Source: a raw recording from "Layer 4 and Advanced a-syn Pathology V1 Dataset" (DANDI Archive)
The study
The authors injected alpha-synuclein preformed fibrils, which seed Lewy-like aggregates, into mouse primary visual cortex (V1) and imaged neuronal calcium there in vivo, in layer 4 at 3-6 months and in another mouse line at a later stage of pathology. The file does not say whether this mouse got fibrils or was a control.

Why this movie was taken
It is one of many runs collected to follow V1 activity, and was not chosen for what it shows. It is a visual stimulation run (labelled DG, read as drifting gratings) in a live Scnn1a-Cre:GCaMP8s mouse, 4 months after injection; stimulus times are not stored. Two-photon imaging of GCaMP8s, targeted mainly to layer 4 excitatory neurons; it brightens when they fire and does not label aggregates. Left: fluorescence, fixed contrast. Right: same field, rise above each pixel's 30th percentile in this clip, 0% (black) to +62% (white); fine speckle is noise, embossed edges are tissue motion. Excerpt of a longer run: 150 frames, 0-59.6 s, each averaging 4 raw frames (10 Hz), so brief events are blurred. Frames rigidly aligned and smoothed; bleaching not corrected. Scale not recorded; the picture may be rotated or mirrored.

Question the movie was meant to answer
Does fluorescence change in cells or across the field during this run, and if so where, when and how synchronously?

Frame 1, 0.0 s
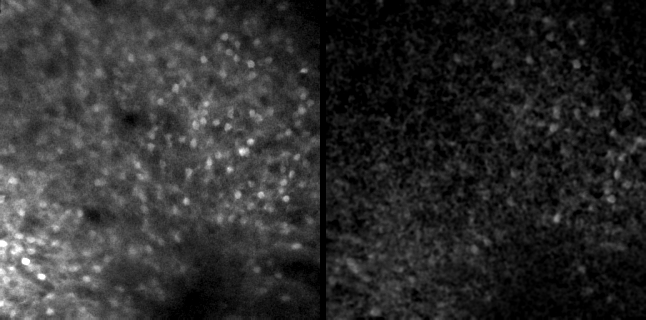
The layer 4 excitatory neurons of this mouse's visual cortex are mostly near their own baseline as the clip opens, with only scattered cells mildly active. Their GCaMP8s-filled somata appear as small bright spots in a hazy neuropil of dendrites, axons and out-of-focus cells. The round dark gaps are probably blood vessels, and the broad dark region may lie under a larger surface vessel. One corner is much brighter, but resting brightness also depends on expression and optical access, so it does not by itself mean more firing.

In mouse V1 generally, these neurons receive thalamic input from the lateral geniculate and pass it on, mainly to layer 2/3. Spikes open voltage-gated calcium channels, and GCaMP8s brightens as calcium binds. Drifting gratings should recruit cells tuned to each orientation and direction; the run asks whether such responses appear and how synchronous they are. Seeded alpha-synuclein could disturb them, but this mouse's treatment is unknown and aggregates are not labelled.

Now, a loose group of somata in the cell-rich region sits modestly above baseline, while the neuropil around the brightest cells is faintly raised and the rest is close to noise. These cells could be spiking sparsely or decaying from earlier activity; one frame cannot say, nor whether a grating is on.

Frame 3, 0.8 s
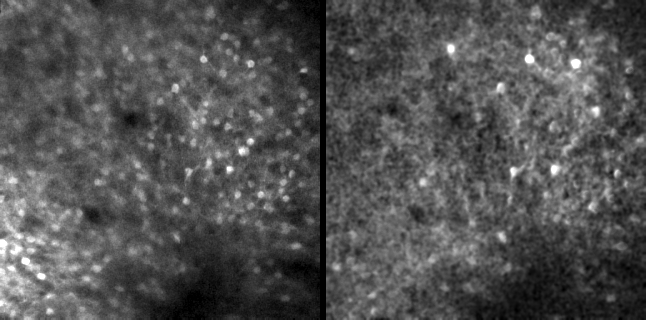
A sparse set of layer 4 neurons fires almost together while the neuropil around them rises, the first clear population event of the clip. At 0.4 s the field was only slightly above its starting level; by 0.8 s about half a dozen scattered somata are strongly bright, several near the top of the range, with silent neighbours between them. Each probably fired a short burst, synchronous to within one 0.4 s step. One neuron was already rising at 0.4 s and now shows calcium in its processes as well as its soma, though a small focus shift could add to that.

The neuropil brightens across most of the field, least over the dark vessel-like areas, so many axons and dendrites are probably active together, with out-of-focus cells contributing. A grating onset would fit, but so would arousal or running. Most of the mildly raised cells seen at the start still stand out from their surroundings as the neuropil rises, so continued or renewed spiking is likelier than simple decay from earlier activity.

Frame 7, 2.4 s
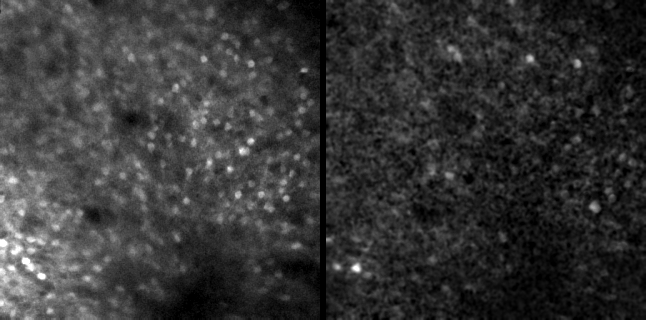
The shared activity subsides, and over these 1.6 s it proves to be a staggered sequence rather than one volley. The neuron with bright processes and two other early responders fade sharply by 1.2 s, as expected after short bursts. Three neurons in the cell-rich part stay strongly bright to 1.2 s, two of them to 1.6 s, and then decline. GCaMP8s signals from a few spikes usually fall within several hundred milliseconds, so these cells probably kept firing longer.

Meanwhile other neurons join late: one on the far side of the cell-rich group is bright from 1.6 s, and a pair in the brightest corner rises by 2.0 s, one still strong now. The neuropil stays partly raised until 2.0 s, then drops across the field by 2.4 s, suggesting that a shared drive has ended. Staggered recruitment could reflect a grating drifting through different receptive fields, but brief movement or arousal remains possible, since embossed cell edges at 1.2–1.6 s indicate tissue motion.

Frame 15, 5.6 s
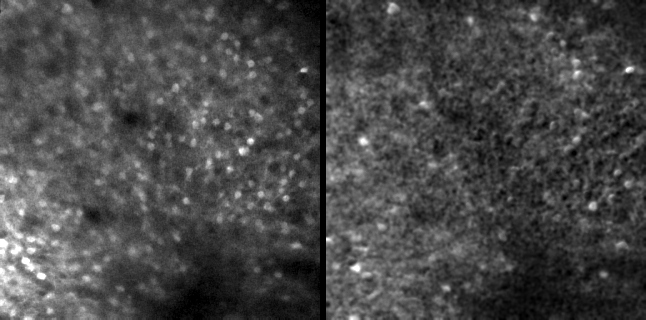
The layer 4 network falls quiet and then becomes active again, in two steps. By 2.8 s only a few somata remain bright, including the late-firing neuron in the brightest corner, and at 3.6 s that cell has faded and the field is at its lowest so far, confirming that the first event ended.

At 4.0–4.4 s the neuropil rises with few strongly bright somata, suggesting activity mainly in axons, dendrites or out-of-focus cells. It is lower again at 5.2 s, then climbs at 5.6 s, most clearly in and around the brightest corner and less in the cell-rich region. Now scattered neurons brighten, several newly, while the corner neuron brightens again from 5.2 s. This looks like partial recruitment of a different set.

A new grating could recruit such a set, but arousal could too. Embossed cell edges at 4.0 and 5.6 s show tissue motion, so a focus shift may contribute, particularly to weak changes in the cell-rich region.

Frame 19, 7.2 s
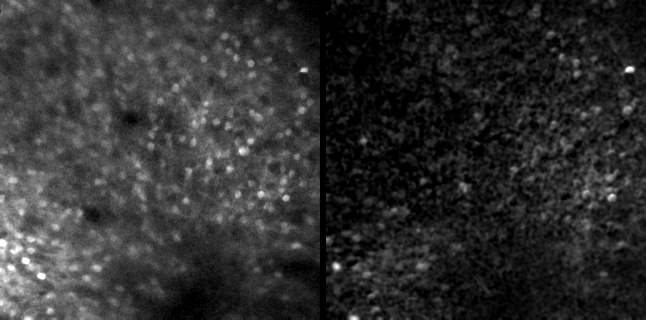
The second population event ends within this interval, and the neurons drop out in a staggered order. The neuropil stays raised through 6.0–6.4 s, weakens by 6.8 s and falls close to baseline by 7.2 s over most of the tissue away from the cell-rich region. An isolated neuron there peaks around 6.0 s and fades over the next 1.2 s, so it probably kept firing before its calcium was cleared.

Two cell-rich neurons become strongly bright only at 6.0 s; one dims by 6.4 s, the other by 6.8 s. In the brightest corner, the neuron active at 5.6 s fades while a neighbour takes over from 6.0 s and stays bright, so nearby cells are not locked together.

At 7.2 s the lower cell-rich region still holds modestly raised somata, one of them recently brightened. Locally tuned visual drive could sustain this, but embossed edges there at 6.4 s leave focus shift possible.

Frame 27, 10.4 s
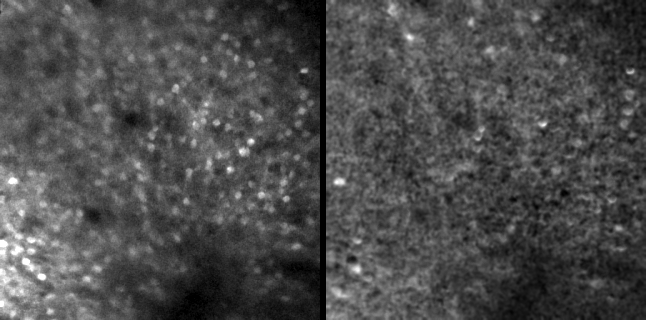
The layer 4 network passes through a brief gap and a partial regional rise, then enters a third field-wide event, carried mostly by neuropil. By 7.6 s the neurons of the brightest corner have largely faded, and the last active lower cell-rich neuron is dimming, so its calcium is probably being cleared. At 8.0 s the neuropil of the sparser tissue and brightest corner rises by about 14–16%, with much less change in the cell-rich region; embossed edges leave motion as part of the cause. One neuron at the outer cell-rich margin stays strongly bright until 8.4 s and fades by 9.2 s, showing that single cells can stay active after shared drive falls.

Between 9.2 and 10.0 s the neuropil rises again, first in the brightest corner and sparser tissue, and by 10.4 s across the field, least over the dark vessel-like area. Few somata join strongly. One beside the brightest corner and another in the sparser tissue are raised at 8.0–8.4 s, dim, and brighten again by 10.0 s, so both follow the local neuropil. The indicator is targeted to layer 4 neurons, so their own axons and dendrites and out-of-focus cells probably carry much of the signal.

A grating or arousal could drive this. Crescent-shaped edges at 10.4 s indicate tissue motion, so those cells are not secure responders.

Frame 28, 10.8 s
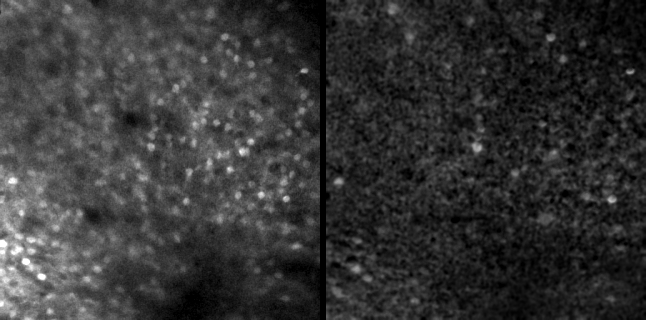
The third field-wide event halves within one 0.4 s step, leaving a few layer 4 neurons standing out. The neuropil, about 17% above baseline at 10.4 s, falls to about 8% across the field, so it is fading fast but has not yet reached baseline. GCaMP8s can decay that quickly if the shared input to axons and dendrites stops abruptly. A focus change may add to so uniform a drop, although the tissue barely moves sideways between the two moments.

The neuron in the sparser tissue and the one beside the brightest corner both dim but stay above baseline, as expected while calcium is cleared. Meanwhile a neuron at the cell-rich edge, showing only a faint rim at 10.4 s, fills in as a bright round soma, and several others deeper in the cell-rich region rise more modestly. Whole-soma brightening against falling neuropil favours spiking, probably late-recruited cells, though a focus change remains possible. Most of the crescent edges seen at 10.4 s vanish, so those cells were not secure responders; one persists.

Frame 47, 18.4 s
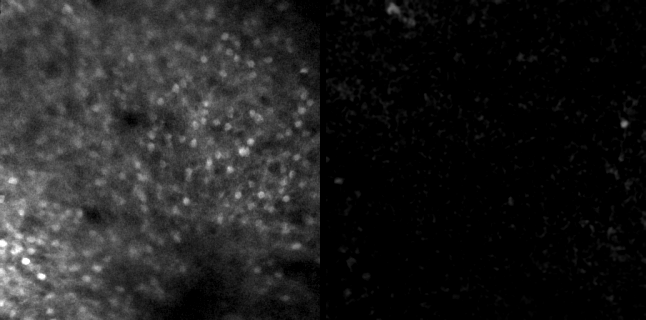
The layer 4 network falls quiet, passes through two more field-wide events, the second brief and strong, and is quiet again at the end. The neuropil is at baseline by 11.6–12.0 s, rises unevenly from 12.8 s, earliest in the brightest corner, and stands about 11% up across most of the tissue at 14.4 s, when scattered neurons, including one very bright cell at the outer cell-rich edge, become active. A diffuse patch in the sparser tissue is probably an out-of-focus cell or dendrites. After a lull at 15.6 s, a rise at 16.0 s is mainly in the sparser tissue and brightest corner, where embossed edges mean motion may shape it.

The field is silent at 16.8–17.2 s. At 17.6 s the neuropil jumps by about 13–15% nearly everywhere within one 0.4 s step, least over the dark vessel-like area, then largely fades by 18.0 s and is gone at 18.4 s. Few somata follow, but the edge neuron, faint at 17.2 s, fires strongly with this rise and then dims, as expected if shared drive re-engaged it. A neuron in the sparse tissue is also active.

The neuron beside the brightest corner drops to baseline at 15.6 s and rises again with the later events, so it follows shared activity. Events roughly 3–5 s apart could fit repeated gratings, but arousal remains possible.

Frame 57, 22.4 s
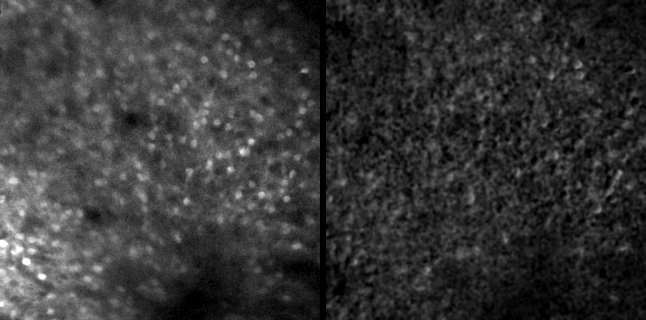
Shared activity returns region by region before spreading across the field. At 19.2 s the neuropil rises only in the lower cell-rich region and beside the dark vessel-like area, with a few bright somata. By 19.6 s this patch has faded. The neuropil of the sparser tissue then rises, peaking at 20.8–21.2 s while most of the cell-rich region stays near baseline.

Such alternation suggests separate inputs reaching different parts of the network, perhaps through retinotopically distinct thalamic or local axons. It is harder to explain by one uniform arousal signal, although uneven tissue tilt or focus shift could contribute.

Few somata follow. One in the sparse tissue is bright only at 20.4 s, two in the brightest corner are active at 21.2–21.6 s, and one near the vessel-like area dims over about 2 s, probably with repeated spiking.

At 22.0 s the signal becomes field-wide, least over the vessel-like area, while the tissue shows almost no embossed edges, so this onset is probably real neuropil activity. Widespread edges appear only at 22.4 s, showing tissue motion that makes individual responders then insecure.

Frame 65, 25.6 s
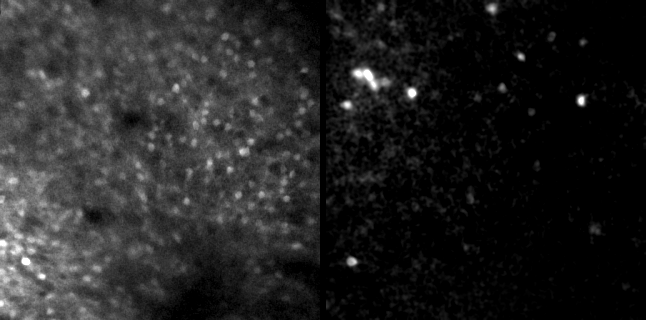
Shared activity breaks up into strong firing by single layer 4 neurons, and the lead passes from the cell-rich region to the sparser tissue. Embossed edges peak at 22.8 s, but by 23.6 s the neuropil is raised mainly in the cell-rich region while the brightest corner is low. Dark, soma-sized gaps there stay near their own resting level as the neuropil around them rises, so they are probably quiet neurons, and several whole somata brighten, so real firing is likelier than motion alone. By 24.4 s some gaps fall below resting level and the tissue deforms slightly, so a focus shift probably joins in.

The neurons take turns. One cell-rich neuron is bright at 22.8–23.2 s, dimmer by 23.6 s and nearly gone by 24.0 s. Another peaks around 24.0–24.4 s with signal in its processes, then decays, while a neighbour of the first brightens to its peak by 24.8 s. In the sparse tissue, an elongated cluster, probably adjoining somata or a soma with a dendrite, starts by 24.0 s. It and two nearby cells are strong by 25.2 s.

At 25.6 s these neurons remain bright though most neuropil is at baseline. Repeated, locally driven firing, perhaps from tuned visual input, fits better than uniform arousal.

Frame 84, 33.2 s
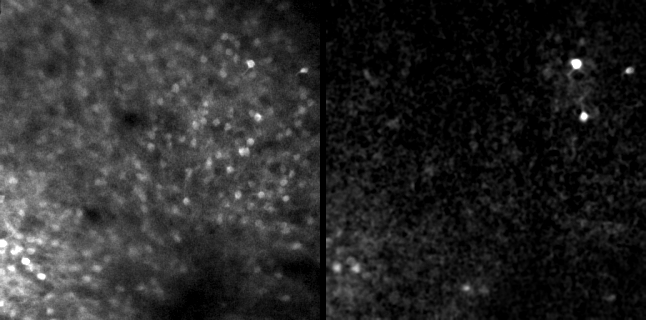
The layer 4 network winds down in two stages, then shared activity returns region by region before becoming field-wide. The neuropil is silent at 26.0 s, rises briefly at 27.2 s, most strongly in the brightest corner and lower tissue, and is gone again by 28.0–28.4 s. The elongated cluster and round neuron in the sparse tissue, with a cell-rich edge neuron, stay strong through that rise and then dim, leaving faint traces at 30.8 s. A decay over several seconds suggests tapering spiking rather than GCaMP8s clearance alone.

At 29.6 s the neuropil rises mainly in and around the brightest corner, where one neuron is strong, and at 30.0 s more widely. By 30.8 s it is raised on the cell-rich side instead, again favouring separate local inputs, although embossed edges at 29.6 s leave motion possible. By 32.0 s nearly the whole field is raised with almost no embossed edges, so broad axonal and dendritic drive is likelier than motion, yet few somata follow. A pair in the corner, bright at 30.8 s, is lower then and recovers by 33.2 s.

At 33.2 s most neuropil has fallen. The outer-margin neuron, brightest at 32.0 s, dims as two cell-rich neurons fire strongly, one with signal in a process. Grating or arousal could start such a sequence.

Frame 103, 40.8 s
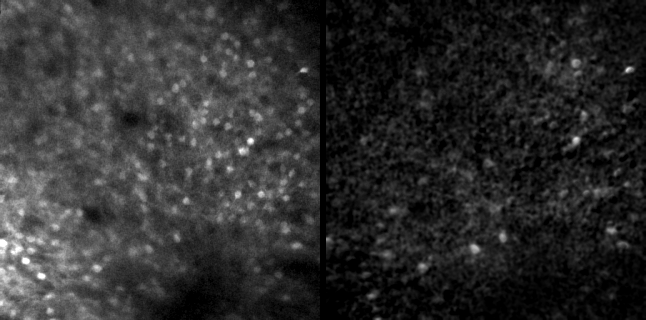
Activity in the layer 4 network alternates between weak shared rises and firing by a few separate neurons. The two strong cell-rich neurons stay bright to 34.4 s while the neuropil rises around them, although crescent edges make the newly raised cells there insecure. By 35.6 s the neuropil is among its lowest levels of the clip; one of the pair is gone and the other is fading beside a briefly active neighbour, probably as firing stops and calcium is cleared.

Neurons then take turns: a mid-field cell is strong at 36.8–37.2 s, has fallen by half at 37.6–38.4 s and is gone by about 39.6 s, while another cell-rich neuron brightens at 38.4 s, with signal beside its soma. That neuron outlasts the neuropil rise at 38.4 s and is only partly dimmed at 40.8 s, suggesting continued firing. The outer-margin neuron returns at 35.6 and 40.8 s, once in near silence, so its bursts need not follow shared drive.

By 40.8 s the neuropil is modestly raised again, with a few neurons active beside the dark vessel-like area. Tuned visual input could produce these turns, but embossed edges leave motion possible for the weaker changes.

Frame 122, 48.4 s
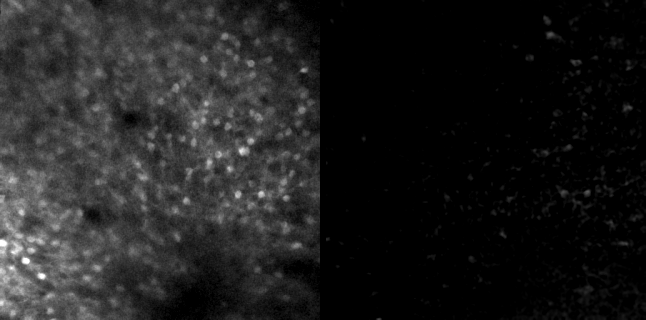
The layer 4 network goes through another field-wide event, which brings in new neurons as others fade and then gives way to near silence. At 42.0 s an adjoining pair of cell-rich neurons, one of them active since 38.4 s, and a cell beside the vessel-like area are bright, but by 43.2 s they have faded as the neuropil rises across nearly the whole field. Three widely separated neurons now fire strongly: the outer-margin cell, already active from 40.4 s, and two that join with the rise at 42.8 s, another cell-rich cell and one toward mid-field. So shared drive again recruits few somata, and the active set changes only partly.

By 44.8 s the neuropil is at baseline, yet these three whole somata remain bright, which argues against a simple focus shift and suggests firing that outlasted the shared input. The mid-field cell is lost by 46.0 s, while the margin cell dims through 47.2 s and is nearly gone at 48.4 s.

The weak rise at 46.0 s comes with embossed edges, so motion may explain much of it. The field reaches its lowest level of the clip at 47.6 s, and at 48.4 s only faint cell-rich signals remain; uncorrected bleaching may deepen this quiet.

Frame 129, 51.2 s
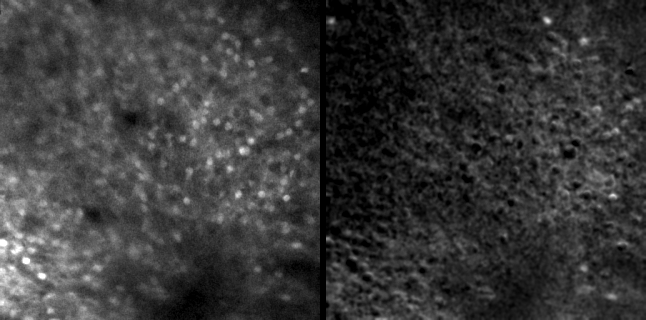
The layer 4 network leaves its near silence in two steps, and one neuron keeps firing across the gap between them. The first rise, at 49.2–49.6 s, is weak and broken into embossed edges, so tissue motion probably accounts for much of it. A neuron at the cell-rich edge, already faintly raised, becomes bright by 49.2 s. It stays strong through the quiet at 50.4 s and is still active at 51.2 s, which suggests repeated spiking independent of the shared signal. A soma at the far margin of the sparser tissue also appears at 48.8–49.2 s and stays raised, by spiking or because movement brought it into view.

At 50.8 s the neuropil rises smoothly on the cell-rich side, while the brightest corner and the sparser tissue stay low. With few edges, this onset favours local axonal and dendritic input. By 51.2 s it is stronger and field-wide, but movement or a focus shift likely contributes: many cells carry embossed edges, and some normally bright somata turn dark, at or below their resting level, within brighter surroundings.

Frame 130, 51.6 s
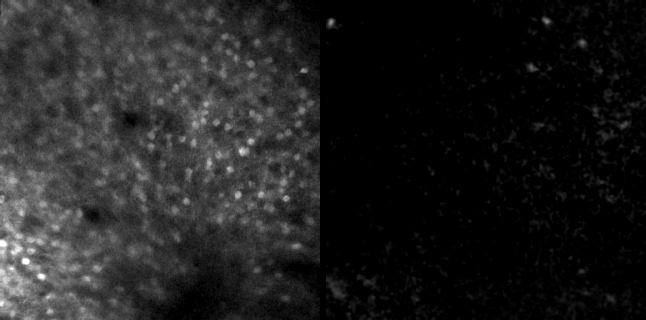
The field-wide event ends within one 0.4 s step, leaving a few layer 4 neurons standing out on their own. The neuropil drops to or below its baseline almost everywhere, with only a faint residue on the outer cell-rich side and in the brightest corner. GCaMP8s can clear much of a brief calcium rise this quickly, but the dark somata and nearly all the crescent edges vanish in the same step. The tissue therefore probably moved back into place, and motion made up a good part of the 51.2 s rise.

The neuron at the cell-rich edge is still active, though its signal has about halved, probably as firing stops or slows and calcium is cleared. A neighbour and another soma nearby stay modestly raised, and the soma at the far margin of the sparser tissue holds nearly the same level it had at 51.2 s. They stand out because their surroundings darken rather than because they newly fire. Their signal survives the loss of the shared rise, which favours spiking in those cells, although a lasting small focus change could also hold it.

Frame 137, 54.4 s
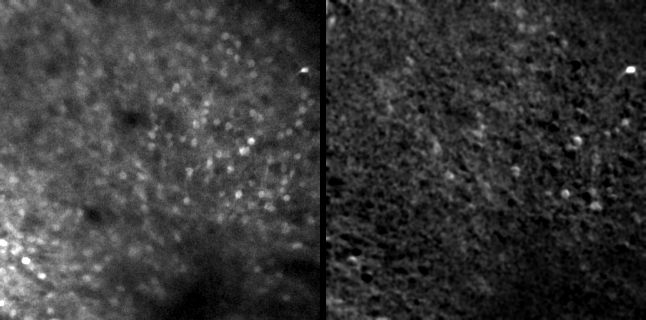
The layer 4 network stays near silence for over a second, then enters another field-wide rise led by one strongly firing neuron. Through 52.8 s the neuropil is at baseline while the neuron at the far margin of the sparser tissue stays raised, and it is still raised at 54.4 s. So steady a signal needs repeated spiking, since GCaMP8s would normally clear a single burst sooner, or a small lasting focus change that keeps this cell in view. The active cell-rich edge neuron sinks slowly and is faint by 54.0 s.

The neuropil rises weakly from 53.2 s, is patchier at 54.0 s and climbs sharply by 54.4 s. The outer-margin neuron brightens at 54.0 s, before that main step, and nears the top of the range with signal in a short process. So large a whole-cell rise favours a real burst. One isolated soma in the sparser tissue is modestly raised from 52.4 s.

Tissue movement probably contributes to the shared rise: dark somata and embossed edges appear at 54.4 s, and the residual shift of the tissue changes from 53.6 s. Grating, arousal or movement could each accompany it.

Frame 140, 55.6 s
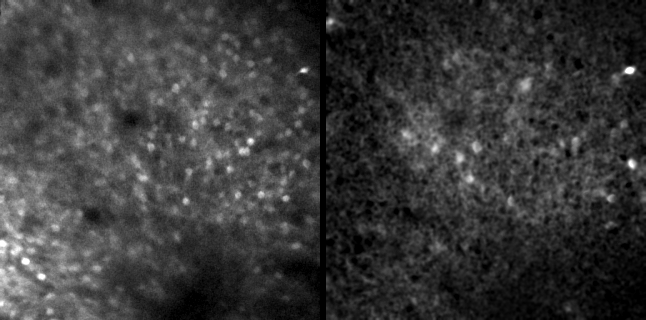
The layer 4 network keeps most of its shared activity as the tissue settles, and the activity then gathers around a cluster of neurons near the dark vessel-like gap at mid-field. Most embossed edges and several bright cell-rich rims disappear by 54.8 s, yet the neuropil falls only slightly, so movement explains the edges but probably not most of the 54.4 s rise. Some normally bright somata still look dark through 55.6 s, so a focus shift may persist.

From 55.2 s the neuropil climbs again, smoothly, in the cell-rich region and mid-field, while the brightest corner and outer tissue stay lower. By 55.6 s it concentrates around the gap, where about five somata are bright. One was already modestly raised at 54.8 s and another filled in at 55.2 s, so recruitment is staggered. Local axonal or dendritic input, perhaps retinotopically restricted, fits this better than uniform arousal, though a small focus change remains possible.

The outer-margin neuron stays near the top of the range throughout, probably by continued spiking. A second neuron at that edge begins to rise at 54.8 s, is clear by 55.2 s and is strong by 55.6 s, so the two do not fire in lockstep.

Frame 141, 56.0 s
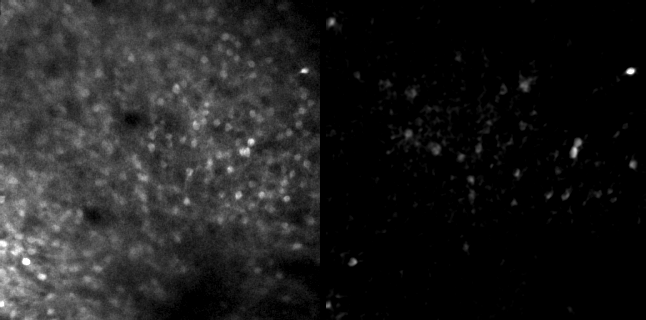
The shared drive around the mid-field gap collapses within one 0.4 s step, leaving a few layer 4 neurons active on their own, as at 51.6 s. Neuropil falls to baseline almost everywhere, with a faint residue beside the gap where it had been strongest. The neurons clustered there dim together but stay above baseline, as expected if their firing stops or slows and calcium is still being cleared. That lingering local signal supports real input at 55.6 s, although a focus shift may have made the wider drop abrupt.

The outer-margin neuron stays near the top of the range, only slightly lower, so it probably keeps spiking without the shared drive, while the second neuron at that edge fades sharply, again showing they are not locked together. In an adjoining cell-rich pair, one soma brightens as its surroundings darken, while the other's total fluorescence falls slightly and stands out mainly against the darker background. One corner neuron rises modestly. Crescent edges on nearby cells show tissue movement, so the first soma's rise may be partly displacement of an already bright cell.

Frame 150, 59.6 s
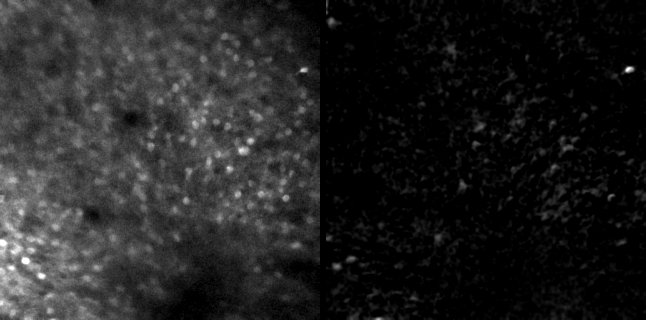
The layer 4 network ends the clip mostly quiet, with weak shared rises and a few neurons firing on their own schedules. By 56.8 s the cluster around the mid-field gap is nearly gone, so its input has probably stopped. The adjoining cell-rich pair dims sharply along with the crescent edges, which supports displacement behind much of its rise at 56.0 s. The pair and a neighbour recover as whole somata at 57.6–58.0 s, probably from sparse spiking.

A mid-field neuron, modestly raised from 56.8 s, jumps to its peak at 58.0 s during a weak shared rise, is still strong at 58.4 s when the neuropil is back at baseline, and fades by 59.2 s: a burst that outlasts the little shared drive there was. The outer-margin neuron dims steadily from 56.0 s, is faint by 58.4–58.8 s and brightens again from 59.2 s, suggesting renewed firing. The faint neuropil rises at 57.6–58.0 and 59.2 s recruit few somata, and tissue motion could produce much of them, since embossed edges are widespread.

Across the run, activity is intermittent, with loosely synchronous field-wide or regional rises and staggered single-cell firing. Without stimulus times, neither can be assigned to gratings, nor linked to alpha-synuclein.

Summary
Layer 4 excitatory neurons of mouse V1 generally turn thalamic input into sparse spiking, which GCaMP8s reports through calcium. Here the network alternated between quiet, shared neuropil rises and staggered firing by a few neurons. About half a dozen somata brightened with the neuropil at 0.8 s, and others joined by 2.4 s. Broad rises followed, including those at 10.4, 14.4, 17.6, 32.0 and 43.2 s. Most recruited few somata, so axons, dendrites and out-of-focus cells probably carried much of the signal. At 19.2–21.2 s the rise moved between regions, and at 55.2–55.6 s it concentrated around a mid-field gap. Single neurons often outlasted the shared signal, as at 25.6, 44.8 and 56.0 s, probably through continued spiking. The rises at 51.2 and 54.4 s carried embossed edges and dark somata, so tissue motion contributed; much of the second outlived its edges. The clip ended mostly quiet, with the outer-margin neuron active again; uncorrected bleaching may slightly exaggerate the late quiet.

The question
Partly. Fluorescence clearly changes in cells: whole somata are bright and change independently at 25.6 and 44.8 s while most neuropil is at baseline. It also changes across the field, most securely at 0.8, 22.0 and 32.0 s, when edges were few; 10.4 s is fairly secure, and 51.2 s is less so because of motion. Neuropil synchrony is loose, within about one 0.4 s step in the sharpest events (0.8 and 17.6 s) but regional at 19.2–21.2 s. Somata are mostly staggered over seconds. Early main events came about 3–5 s apart, but no strict rhythm was established. A spontaneous run from the same mouse a month later shows similarly broad, irregular rises, so such rises need not come from gratings. Without stimulus times, running or pupil records, or treatment identity, the movie cannot assign the changes to gratings, arousal or alpha-synuclein.

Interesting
First, broad neuropil rises recruited few somata (17.6, 32.0, 43.2 s). Subthreshold or narrowly tuned somatic responses to shared input could explain this; in layer 2/3 of V1, neuropil responds to gratings more reliably than somata do and fluctuates coherently over at least 200 µm [PMC5519560]. Confidence is moderate, because out-of-focus cells and motion contribute. Imaging axonal and soma-targeted indicators separately, with a calcium-insensitive reference, would test it.

Second, neuropil activity alternated between regions (19.2–21.2 s; 29.6–30.8 s). Retinotopically separate inputs could do this, but so could tissue tilt. Confidence is low to moderate. Retinotopic mapping with small stimuli, plus volumetric motion tracking, would separate them.

Third, the outer-margin neuron fired repeatedly, stayed bright from about 54.4 to 56.0 s through a collapse of shared signal, then dimmed over about 2 s, and was active in near silence at 35.6 s. It could be strongly tuned, hyperexcitable or slow to clear calcium. I am fairly sure the activity is real, but not of its cause. Faster imaging with timed gratings, targeted electrical recording, and comparison of fibril and control mice with aggregate staining would test these.

